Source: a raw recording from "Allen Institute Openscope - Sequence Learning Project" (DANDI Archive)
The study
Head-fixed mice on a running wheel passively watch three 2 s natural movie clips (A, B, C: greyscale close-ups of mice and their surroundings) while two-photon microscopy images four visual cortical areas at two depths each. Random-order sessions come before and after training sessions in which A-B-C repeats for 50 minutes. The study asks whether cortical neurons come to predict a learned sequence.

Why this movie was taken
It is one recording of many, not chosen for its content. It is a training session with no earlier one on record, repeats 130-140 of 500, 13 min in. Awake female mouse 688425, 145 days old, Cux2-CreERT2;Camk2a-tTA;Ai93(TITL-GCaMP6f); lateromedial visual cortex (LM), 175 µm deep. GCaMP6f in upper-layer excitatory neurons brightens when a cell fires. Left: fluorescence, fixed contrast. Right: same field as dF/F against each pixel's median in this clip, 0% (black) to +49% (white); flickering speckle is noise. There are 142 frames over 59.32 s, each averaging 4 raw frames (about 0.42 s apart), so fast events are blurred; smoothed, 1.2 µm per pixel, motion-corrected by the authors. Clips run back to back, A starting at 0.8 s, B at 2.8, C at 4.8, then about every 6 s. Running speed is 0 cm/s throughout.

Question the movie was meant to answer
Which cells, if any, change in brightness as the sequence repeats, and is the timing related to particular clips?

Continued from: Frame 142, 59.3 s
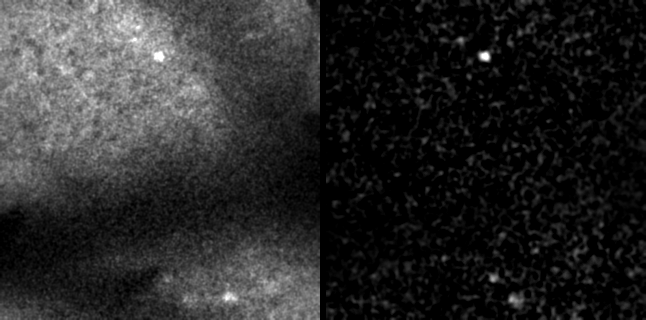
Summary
Upper-layer excitatory neurons in LM receive visual and feedback input and fire sparsely; GCaMP6f reports each burst as brief brightening. Over about ten A-B-C cycles, while the mouse sat still, the same small sets of neurons fired in a recurring order: an early-A cell (about 0.3 s into A), a mid-A cell (about 1.1 s), B cells (0.5 to 1.3 s), late-B cells, a pair around the B-to-C change, then a mid-C group (1.0 to 1.4 s). Response strength varied several-fold between repeats, and other strong bursts, such as the group at 47.5 to 48.8 s, followed no clip. Most signals faded within about a second, so cells responded to moments within clips rather than to whole clips.

A larger-patch neuropil rise of about 8% at 7.6 s was the biggest shared event. On average that neuropil was about 2% higher in mid-A and at the end of C. Brief movement may contribute to single events, most clearly at 56.0 s.

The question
Yes: individual cells change brightness, and many are locked to the sequence. Of 95 places with clear transients, 28 repeated well from cycle to cycle at the 6.0 s period, and none did when the same signals were compared at periods of 4 to 5.5 or 6.5 to 8 s. The margin neuron fired at all ten B-to-C changes. An edge cell fired at nine, once weakly, and at 10.5 and 52.6 s it was strong about 0.3 s before C, probably too early for C's own input. The early-A neuron rose in every A, faintly in two; the vessel-side B soma rose in nine of ten B clips, and the mid-C inner neuron in nearly every C. Late-C responses are weaker, appearing in only a few repeats.

Fixed order alone cannot separate visual drive from prediction. In a random-order recording of the same field four days later, with the mouse running, a cell at the margin neuron's place fired at the end of all six B clips, whichever clip or grey screen followed, and at none of seven C onsets not preceded by B. If it is the same cell, it is driven by the end of B and is not responding to or predicting C. The B and mid-C cells kept their clip timing there too. Most locking here is therefore probably visual drive; a smaller learned component is not excluded.

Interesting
1. The edge cell leads the margin neuron, by one sample at 10.5 and 52.6 s, and was silent at 40.8 s when the margin neuron fired strongly. They probably follow different moments in late B. The lead is fairly sure, its cause is not. Full-rate traces across all 500 repeats, and random-order sessions, would test it.

2. The mid-C cells keep their timing while their strength changes several-fold, and partners fail independently. In primary visual cortex, responses to a repeated natural movie were stable in time but unstable in gain across weeks [PMC8397750]. Arousal or gaze may set gain here within a minute, though running was zero throughout. My confidence in the cause is low; pupil and eye tracking would help.

3. One smaller-patch cell stays bright throughout yet shows no clear transient. It may have high indicator expression or sustained calcium. In the random-order recording four days later, a cell in that place shows strong transients, so it is probably not silent or dead. Checking for nuclear filling and following it across sessions would show whether its state or its input changed.

